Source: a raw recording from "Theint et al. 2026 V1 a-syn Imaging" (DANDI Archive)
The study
Lewy body dementias involve alpha-synuclein aggregates in cortical neurons and impaired visual perception. The authors inject primary visual cortex (V1) of Thy1-jRGECO1a mice with alpha-synuclein pre-formed fibrils, which seed aggregates, or a control solution, and image the awake mice through a cranial window over the following months.

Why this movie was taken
It is one of many recordings collected to measure spontaneous and visually evoked activity. Mouse 649, awake and head-fixed, faces a black screen 1 month after injection; the file does not say which injection it received. Two-photon imaging of upper-layer V1. jRGECO1a, a red calcium indicator, brightens when neurons and their processes fire; it does not report aggregates. Left: fluorescence. Right: dF/F in the same field, against each pixel's 30th percentile, black 0% to white +79%; faint flickering grain is photon noise. The 59.6 s excerpt (raw frames 1928-2527 of 3000, 10 Hz) has 150 frames, 0.4 s apart, each averaging 4 raw frames. Pixels 1.1 µm. Frames were rigidly aligned; motion in depth and bleaching are uncorrected. No stimulus is given.

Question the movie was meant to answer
What spontaneous calcium activity occurs in this field, where, when, and how is it distributed among cells and processes?

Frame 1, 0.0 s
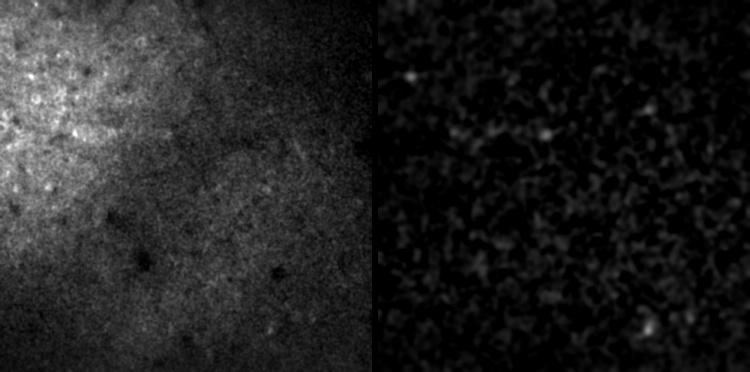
Upper-layer V1 is mostly quiet at this moment, with activity confined to a few isolated points. The tissue is a mesh of excitatory neurons, their dendrites and passing axons, threaded by blood vessels and by inhibitory cells and glia that the Thy1 promoter largely leaves unlabelled. When a labelled neuron spikes, voltage-gated channels admit calcium, jRGECO1a binds it and brightens, then fades as pumps clear the calcium. The fade is fast: in V1 of anaesthetized Thy1-jRGECO1a mice the signal halves in about 110-180 ms [PMC6181368], so a cell that stops firing can lose most of its signal within one 0.4 s frame. In other awake-mouse recordings, cortex without a visual stimulus still fires, driven by recurrent input, arousal and movement, usually sparsely but sometimes in shared bursts. The recording probes that ongoing activity; it cannot show aggregates, and we don't know whether this mouse received fibrils.

Resting fluorescence shows small bright cell bodies packed in one corner of the field and finer, dimmer neuropil elsewhere; the round dark gaps are probably vessels or unlabelled cells. That gradient may reflect expression, depth or window clarity, so dim tissue need not be silent. In dF/F, about four compact spots stand above the grain, widely separated, including one in dim tissue far from the bright corner. They are probably single somata or short process segments. The close-up region holds only one clear spot, at its edge, and no broad neuropil signal accompanies them.

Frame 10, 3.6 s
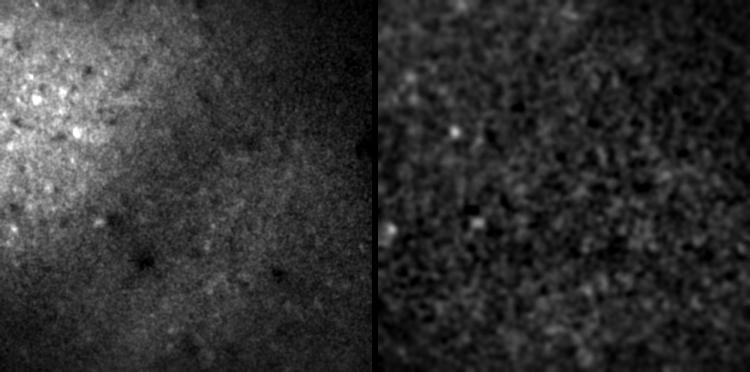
Individual neurons are firing in brief, staggered bouts, and the set of active cells changes within a second or two. Around 1.2 s at least three compact spots, probably somata, brighten together in the densely labelled corner. One stays bright at 1.6 s while the others dim, is undetectable by 2.4 s, and returns by 2.8-3.6 s, which suggests two separate bouts of spiking. A cell beside the dark, probably vascular gap is faint at 1.6 s, is lost at 2.4 s, peaks at 3.2 s and has largely faded 0.4 s later, as expected when a short burst ends and calcium is pumped out. At 2.4 s the corner is quiet while cells in dimmer tissue are active, confirming that dim regions are not silent.

A diffuse rise of about 10% accompanies the activity at 1.2 s and again, slightly larger, at 3.2-3.6 s. Shared input to neuropil is the likelier cause, perhaps with arousal or movement, because the resting outlines of cells and vessels hold steady through it. A small depth movement can't be excluded, so I wouldn't yet call it population synchrony.

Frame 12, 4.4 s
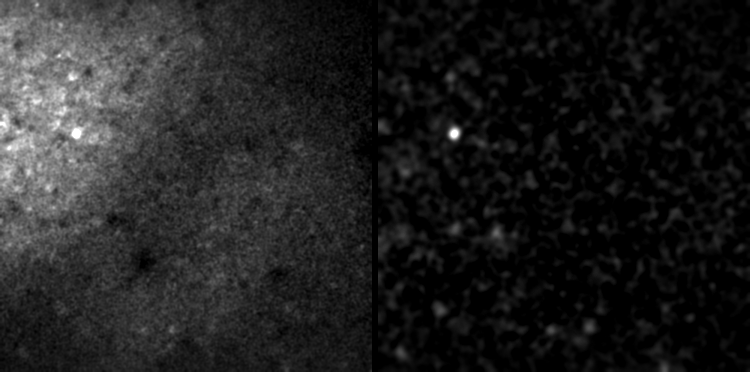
One neuron in the densely labelled corner keeps firing while the tissue around it quiets. Its jRGECO1a signal climbs from moderate at 3.6 s to strong at 4.0 s and remains high at 4.4 s. A single brief burst would have faded by then, so spikes are probably still adding calcium faster than it is cleared. This is the same corner cell that returned by 3.2-3.6 s.

Other cells join only briefly. The neuron beside the probable vessel and one at the field's edge are lost from view by 4.0 s, when several scattered spots in the dimmer tissue light up; most weaken or disappear by 4.4 s, though a few persist faintly.

The diffuse signal falls throughout, ending the rise seen at 3.2-3.6 s. Shared neuropil input has probably waned, since the resting picture shows no change of plane. The persistent cell brightens against that fall, which makes a field-wide artefact an unlikely explanation for its activity.

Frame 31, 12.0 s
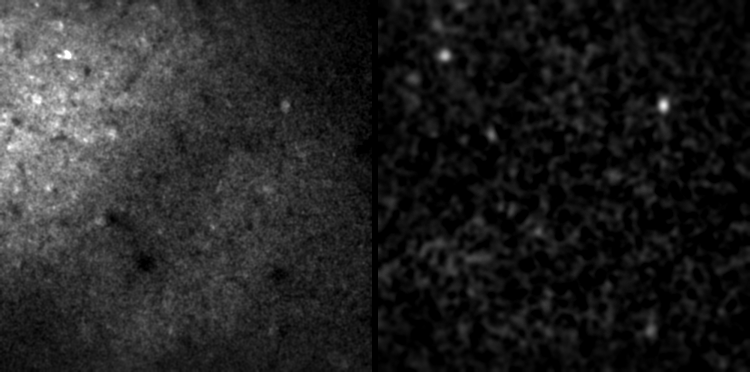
Activity passes from one small set of neurons to another, with no shared burst. The persistent corner neuron fades from 4.8 s and is undetectable by 5.6 s, so its spiking had stopped or slowed enough for calcium to be cleared; it returns only weakly at 6.8 s. The whole field is lowest at 5.6 s, about 5% under baseline, yet a cell at the field's edge brightens then. Neuropil input probably dipped while cells and vessels stayed in place; the edge cell shows that the lull isn't complete silence.

A different neuron, near the first, stirs by 7.2 s and stays the strongest from 8.0 to 9.2 s. With an indicator this fast, more than a second at that level means repeated or continuing spikes. It is weaker from 9.6 s but still present at 12.0 s, so it probably kept firing at a lower rate. Paired spots at the field's edge at 9.6 s may be neighbouring cells sharing input. At 11.6-12.0 s another corner cell is strongly active, joined at 12.0 s by a round soma in the dimmer tissue, while another dim-region spot recurs weakly.

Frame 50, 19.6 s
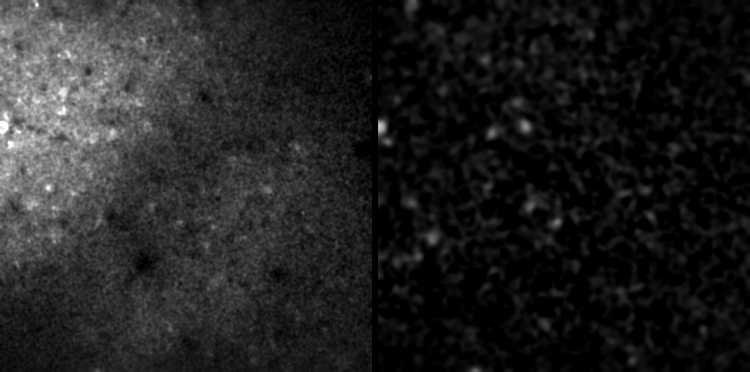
Individual neurons keep taking turns, and some return. The cell at the inner margin of the densely labelled corner, faint at 12.0 s, is strong at 12.4-13.2 s, weak at 16.0 s, and active again at 19.2-19.6 s beside a neighbour first lit at 18.4 s. This suggests separate bouts of spiking, perhaps from shared local input. The corner neuron that dominated at 4.4 s flashes strongly at 15.6 s and is nearly gone 0.4 s later. At 16.8 s two other corner cells become the strongest of the interval, again for about one frame. The dim-region soma from 12.0 s is lost by 13.2 s, and another dim-region cell peaks at 17.2 s and recurs weakly at 19.6 s.

At 14.4 s a diffuse signal rises mainly in the far dimmer tissue, reaching about 20% there against 5% in the corner, and is gone by 14.8 s. Such a local rise suggests that dendrites and axons in that patch received input together; the resting outlines don't shift with it. At 18.4 s several corner spots brighten together amid a wider diffuse rise, then most fade by 19.6 s: the nearest thing here to a small group event. A ring-shaped soma at the field's edge is then strongest, its dark centre probably the nucleus.

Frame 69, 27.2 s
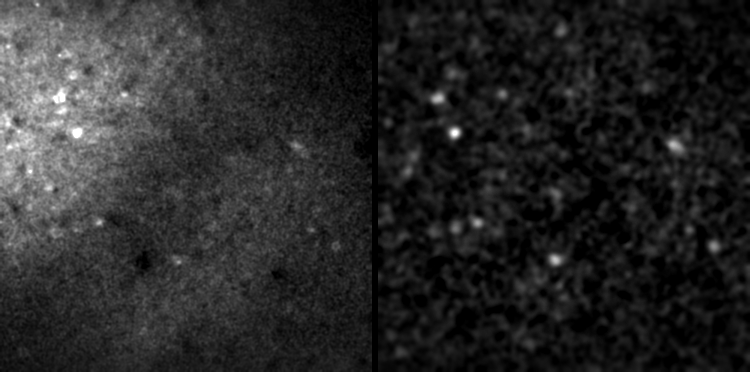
The network falls quiet, then scattered neurons become active together in the broadest group event seen so far. The edge soma is lost by 20.8 s, when a new pair at the corner's margin lights up, one of them elongated and so possibly including a dendrite, with a slight diffuse rise; by 22.0 s the corner has mostly dimmed and two or three dim-region cells take over. These too are gone by 23.2 s. One cell near the field's border is active at 24.8 s, and few signals remain at 26.0 s.

The corner soma that dominated at 4.4 s stirs at 25.6 s, builds from 26.0 s and is strong by 26.8-27.2 s, so its spiking intensified over about a second rather than in one burst. By 27.2 s at least six compact spots are lit across both corner and dim tissue. Such scattered cells probably received a common drive, perhaps arousal or movement, after a lull in input. The diffuse signal rises as well. Fine resting detail changes slightly just before, at 26.4-26.8 s, so a small depth movement may accompany the onset, but the picture is back to normal at 27.2 s, which favours real shared activity.

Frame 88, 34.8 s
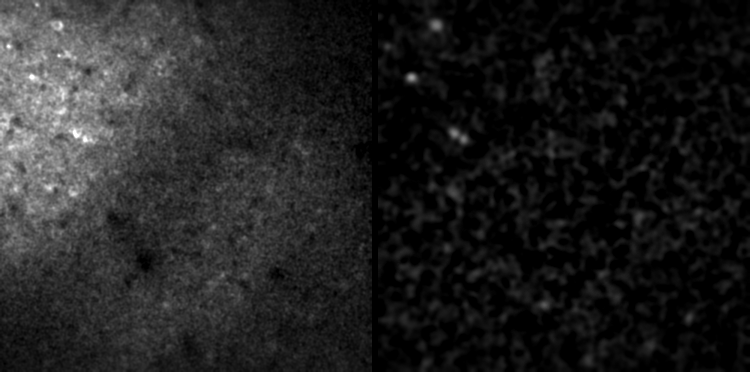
Shared bouts recur about every second or two, separated by brief lulls, then activity narrows to the densely labelled corner. The 27.2 s group continues at 27.6 s with another corner soma now strong. The dominant corner soma stays bright to 28.8 s, joined by the cell beside the probable vessel at 28.4-28.8 s, while most of their partners fade. Both are lost by 29.6 s, when two other cells are weakly active. At 30.4 s these two cells return with a third corner cell and a field-wide neuropil rise; at 31.2 s the same soma flares with a mostly new set in the dimmer tissue. The bouts may share a drive without recruiting a fixed group.

Neuropil pulses at 30.4, 31.2 and 32.4 s, each time about 10% above baseline, and drops back between. The soma is still strong at 31.6 s, when neuropil is down, and undetectable at 32.4 s, when neuropil is up again. Its signal therefore follows its own spiking, not general brightening. A dim-region cell is strongest at 32.4 s, near a faint curved streak that may be a process, and another at 33.6 s, before both fade by 34.8 s. The corner soma returns moderately beside a close neighbour active since 33.6 s, perhaps through shared local input; a ring-shaped soma nearby is also active.

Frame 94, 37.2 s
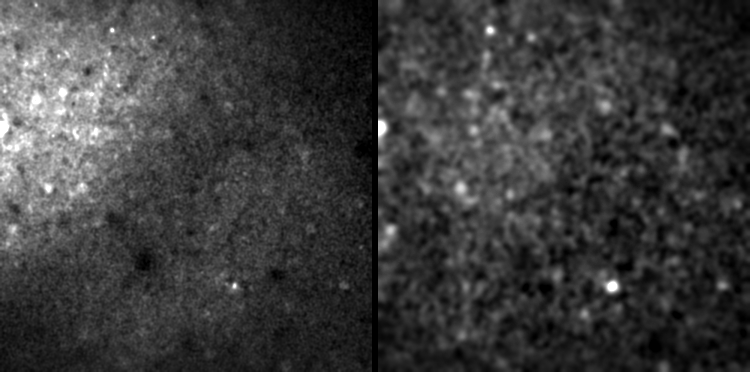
One corner neuron completes a strong bout of spiking, then a different, scattered set becomes active in a new group event. One member of the close pair active at 34.8 s, the corner soma that dominated earlier, climbs sharply between 35.2 and 35.6 s and stays strong to 36.4 s, while its partner fades and two other corner somata drop out. With this indicator's fast decay, spikes probably kept adding calcium until about 36.4 s; the signal is only moderate at 36.8 s and lost in the next frame, as expected when firing stops and pumps clear the calcium.

The field is nearly silent at 36.8 s. Within 0.4 s, a soma at the field's edge, a compact spot in the dimmer tissue and several weaker ones light up, with a diffuse rise of about 20%, strongest in and beside the densely labelled corner and about half as strong at the far end of the dim tissue. Shared drive, perhaps arousal or movement, could recruit cells and neuropil this abruptly. Some fine resting detail changes at the same step while vessels and most dark nuclei stay put, so a small depth movement may add to the brightening, but it doesn't readily explain the graded neuropil rise.

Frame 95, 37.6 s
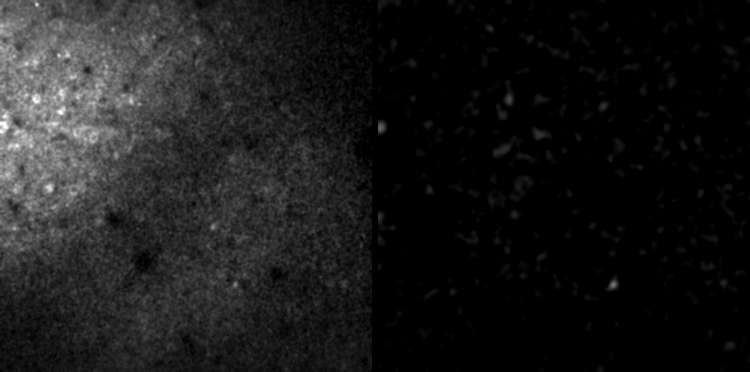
The group event at 37.2 s ends within 0.4 s, about as fast as jRGECO1a can report once firing stops. The edge soma and the compact dim-region spot drop to roughly half, the other active spots become faint or undetectable, and neuropil falls from about 20% above baseline to just below it. Cells that stopped spiking early in the interval would have cleared nearly all their calcium by now; the two that remain visible probably fired latest or most strongly.

The resting picture supports this reading. Small bright points near the densely labelled corner vanish and the edge soma dims, as active structures should when their calcium falls, while vessels, dark nuclei and the silent cell bodies keep their places. The focal plane therefore seems to hold between these two moments, and the collapse probably reflects the end of a shared input to cells and neuropil, although a slight movement could account for the dip just below baseline. One shared pulse this brief suggests that the cells were driven together, not that they triggered each other in a chain.

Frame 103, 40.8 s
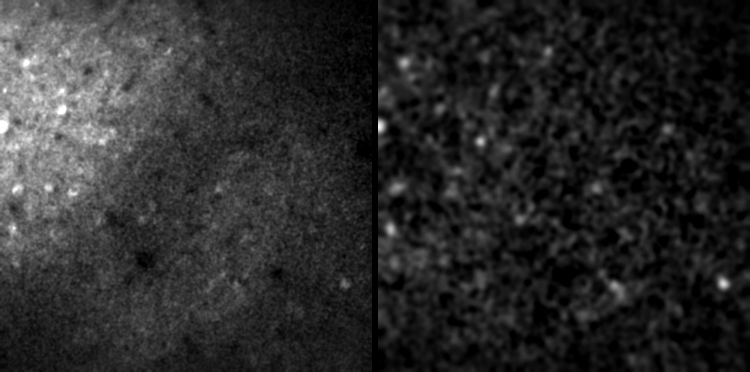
One neuron in the dimmer tissue fires a strong bout in a nearly quiet field before activity spreads across several cells. The compact spot left from 37.6 s brightens again at 38.0-38.4 s as neuropil partly recovers, with a small point in the corner and the edge soma joining at 38.4 s, then is lost by 38.8 s. By then a separate soma nearby is by far the brightest in the field, with only a cell near the far border also clearly active. It stays bright through 39.2 s and is weak at 39.6 s, consistent with spiking that stopped and calcium being cleared. Neuropil changes little while it is bright, so a field-wide artefact is unlikely.

A cell at the inner margin of the densely labelled corner flares at 40.4 s and is weaker by 40.8 s, when the edge soma, several corner cells and the border cell are active together. The border cell therefore probably had two bouts. Neuropil rises with this group, and the edge soma regains its solid body as its calcium climbs. Shared drive could recruit cells and neuropil together; fine resting detail departs slightly from usual at 40.8 s, so a small focus change may contribute.

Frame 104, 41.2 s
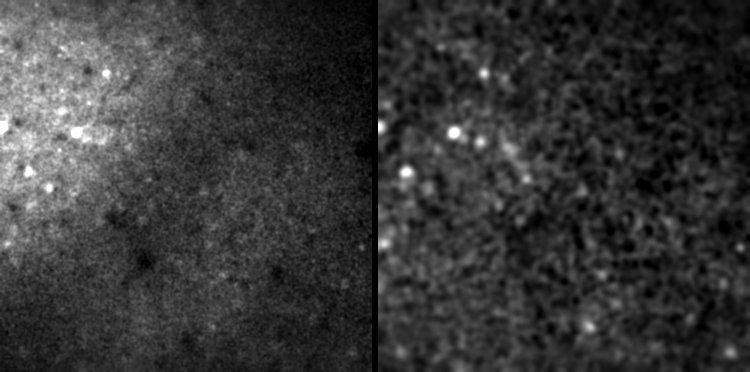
Activity shifts within 0.4 s to a largely different set of cells, concentrated in and beside the densely labelled corner. Two corner somata undetectable at 40.8 s become the strongest in the field, and a third brightens farther along the corner. One is the soma that dominated at 4.4, 27.2 and 36.0 s. The edge soma and another corner cell stay active, so part of the group carries over. Beside the corner, an elongated structure some tens of microns long, possibly a dendrite or axon, brightens together with a compact spot at its end, and neuropil rises to about 15% above baseline across the field.

Shared input arriving at local cells and their processes could explain the new signals. The losses fit clearance: the border cell falls to well under half and the cell at the corner's inner margin weakens, both within what this fast indicator allows in 0.4 s. The fine resting pattern differs slightly more than usual here, although the main vessels and dark nuclei stay in place. A small depth movement is therefore possible, but the exchange of active cells is probably mostly a real change in who is firing.

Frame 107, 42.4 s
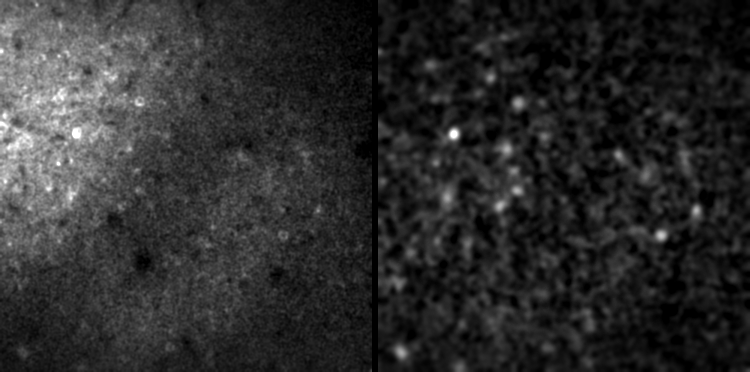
One corner soma sustains its activity while its neighbours change around it, during the longest neuropil rise of the recording so far. Strong at 41.2 s, it is still the brightest cell at 42.4 s; with calcium cleared in a fraction of a second, that requires spikes through most of the interval. Its body stays solid and in place as other signals come and go.

The other strong corner soma is still bright at 41.6 s and lost by 42.0 s, as clearance predicts. A further corner cell appears only at 41.6 s. Close to the cell farther along the corner, a spot about one cell diameter away brightens at 42.0 s and then fades, so it is probably a neighbour taking over. At least two dim-region cells are also active, one at 41.6-42.0 s and one peaking at 42.0 s.

Neuropil stays 15-19% above baseline from 41.2 to 42.0 s and halves by 42.4 s, so shared input probably continued for about a second. At 42.4 s several weak to moderate spots remain in both regions. Two are ring-shaped somata, outlined because calcium-bound indicator brightens the cytoplasm around a dark nucleus. The fine resting pattern differs slightly from usual, so a small depth movement may help reveal them.

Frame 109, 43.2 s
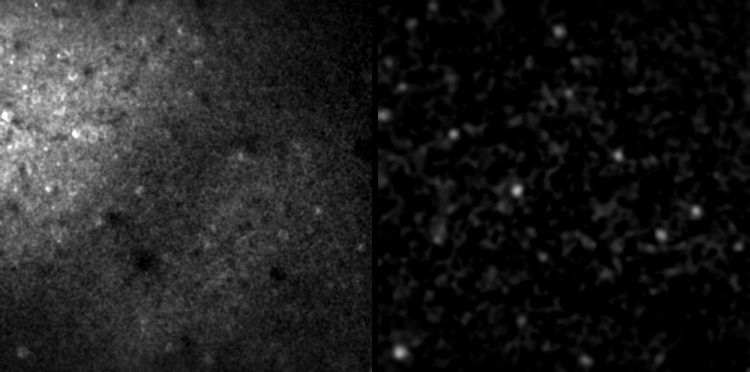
The strong corner soma winds down its bout while a cell just beyond the densely labelled corner briefly takes over. The corner soma falls to moderate by 42.8 s and is still visible at 43.2 s; a signal that lingers this long in a fast indicator suggests that it is firing at a lower rate. The other cell, moderate at 42.4 s, is the field's brightest at 42.8 s and then eases, while its close neighbour fades steadily. That pair may share local input, but only one member brightened.

Neuropil falls back to its ordinary quiet level, yet several scattered spots remain, including a dim-region cell active throughout. Another dim-region cell, the ring-shaped soma seen at 42.4 s, drops to less than half at 42.8 s and partly returns at 43.2 s. Calcium can clear that fast, and its outline comes and goes because its cytoplasm brightens and dims, so two short bouts are the simplest reading. The end of the neuropil rise together with scattered continuing cells suggests that the shared input stopped while individual cells went on firing. Small differences in fine resting detail persist, so a slight focus change isn't excluded.

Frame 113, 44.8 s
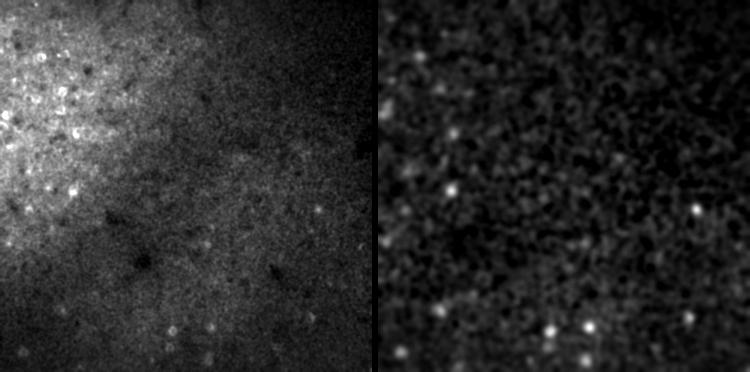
Two neighbouring somata in the densely labelled corner brighten one after the other, then several cells become active together in the dimmer tissue. The first corner soma is moderate at 44.0 s and lost by 44.4 s, when its neighbour is the strongest signal in an otherwise nearly quiet field. Shared local input could fire them in turn. The neighbour falls to about a third by 44.8 s, as calcium clearance predicts, and its solid body becomes a ring as the excess signal fades.

One dim-region cell climbs through 43.6-44.0 s, while neuropil changes only modestly, so it was probably spiking. It then weakens at 44.4 s and returns at 44.8 s, most simply as a second bout.

At 44.8 s at least four cells beyond the probable vessel light up, several as ring-shaped somata, with a solid body at the corner's margin and a diffuse rise of about 10%. Some fine resting detail changes at this step, but the overall pattern stays close to normal. A shared drive is the likelier cause, although I can't tell whether these cells began firing together within the 0.4 s.

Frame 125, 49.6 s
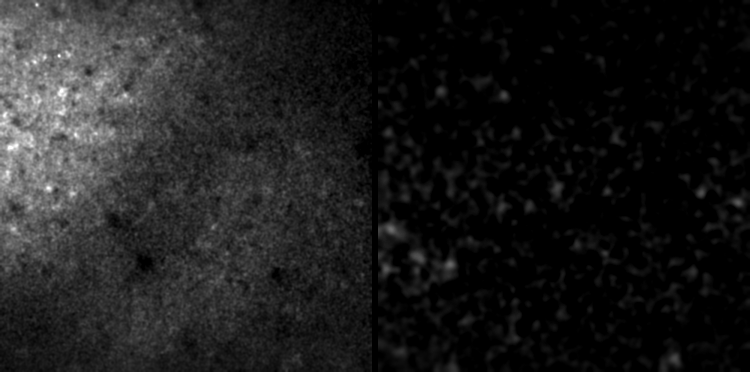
A neuron beyond the inner margin of the densely labelled corner becomes the most persistent signal in one of the busiest stretches, then nearly the whole field goes dark. Another margin cell is strongest at 45.6 s and weaker by 46.0 s, as calcium clearance would predict, while a pair in the dimmer tissue lights up at 46.4 s. One member of that pair peaks at 47.6 s and lasts to 48.0 s, so it kept spiking after its partner faded. The persistent neuron is strong from 46.0 to 47.2 s, less than half as bright at 47.6 s and strong again at 48.8 s, probably two bouts. Other bouts overlap: a corner pair goes and returns between 45.6 and 47.6 s, two separate cells flare at 48.4 s, and one corner soma is strongest at 49.2 s with a diffuse rise of about 9%.

By 49.6 s only weak spots remain, mainly along the corner's margin toward the probable vessel, and neuropil is back at baseline. Vessels and dark nuclei stay where they were, and somatic outlines fade mainly because the cytoplasm has dimmed. The darkness therefore probably reflects a real pause in shared input, though weak or unlabelled activity could continue unseen.

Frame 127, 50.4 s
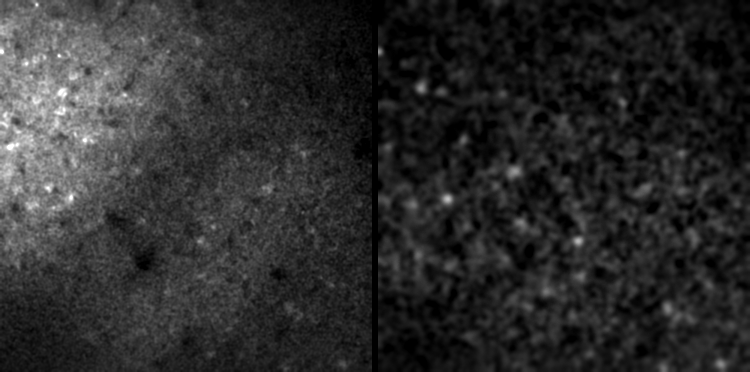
Neurons become active again after the dark spell, first one cell alone and then a scattered group. At 50.0 s the field is still nearly dark and the weak spots along the corner's margin have mostly gone, yet one soma in the dimmer tissue brightens in both resting fluorescence and dF/F. By 50.4 s it has weakened to a diffuse patch even as neuropil rises around it. Moving against the field both times, it probably fired briefly and then cleared its calcium.

By 50.4 s at least five compact spots appear, including a soma at the densely labelled corner's margin, a cell farther into the corner and several in the dimmer tissue. Neuropil rises with them, by about 15-20% in the far dim tissue but only about 5% in the outer part of the corner. Vessels, dark nuclei and silent cell bodies keep their places across this step, so the group was probably recruited rather than revealed by a change of focus. The uneven neuropil rise suggests an input that reached the dim tissue most strongly, perhaps linked to arousal or movement, neither of which is measured here.

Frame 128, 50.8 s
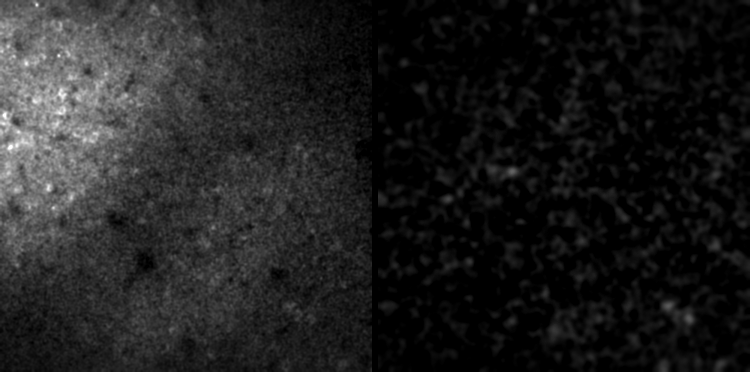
The scattered group seen at 50.4 s ends within 0.4 s, while a close pair of cells in the far dimmer tissue remains active. The soma at the densely labelled corner's margin falls from strong to faint, the cell farther into the corner nearly vanishes, and a compact dim-region spot is reduced to about a third. The cell just beyond the margin also dims but is still visible. Neuropil drops with them almost everywhere. This is the pace expected of this fast indicator when a brief bout stops, and the resting picture is almost identical to the previous moment. The group was therefore probably a single short pulse of shared input rather than cells passing through the focal plane.

The far pair behaves differently: one member weakens only modestly and its neighbour brightens slightly against the general fall. They may be firing on shared local input that outlasts the wider drive.

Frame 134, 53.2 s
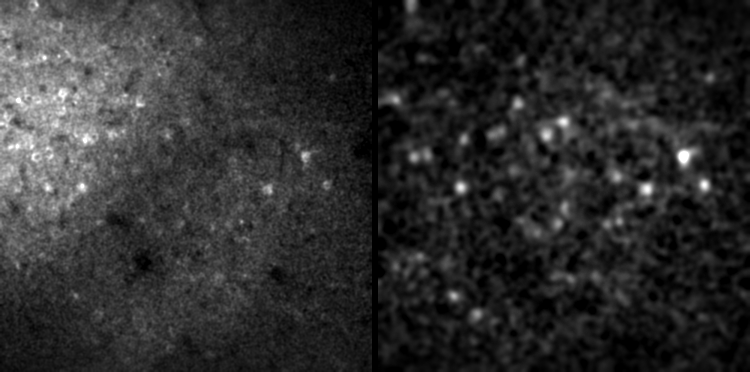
The field passes through another lull, then produces the broadest set of active cells so far. The far pair is lost by 51.2 s. As neuropil reaches its low at 51.6 s, the corner soma that dominated at 42.4 s flares strongly, then is weak by 52.0 s. A dim-region cell rises and falls more gradually from 51.2 to 52.0 s, so it probably kept spiking longer.

At 52.8 s about eight cells light up across both regions, and by 53.2 s a dozen or so. Three neighbours in the dimmer tissue strengthen together in place; the brightest has short tapering extensions, probably proximal dendrites. Their continued rise suggests real firing, perhaps on shared input linked to arousal or movement.

The cells at the corner's margin change identity: those bright at 52.8 s dim as a new pair appears. Neuropil rises most in the tissue between the corner and the brightest cells, to about 18%, and by only about 5% at the outer corner. Somata are outlined as their cytoplasm brightens. Fine resting detail differs a little at 53.2 s, so a slight focus change may add to the group, but it can't be its main source.

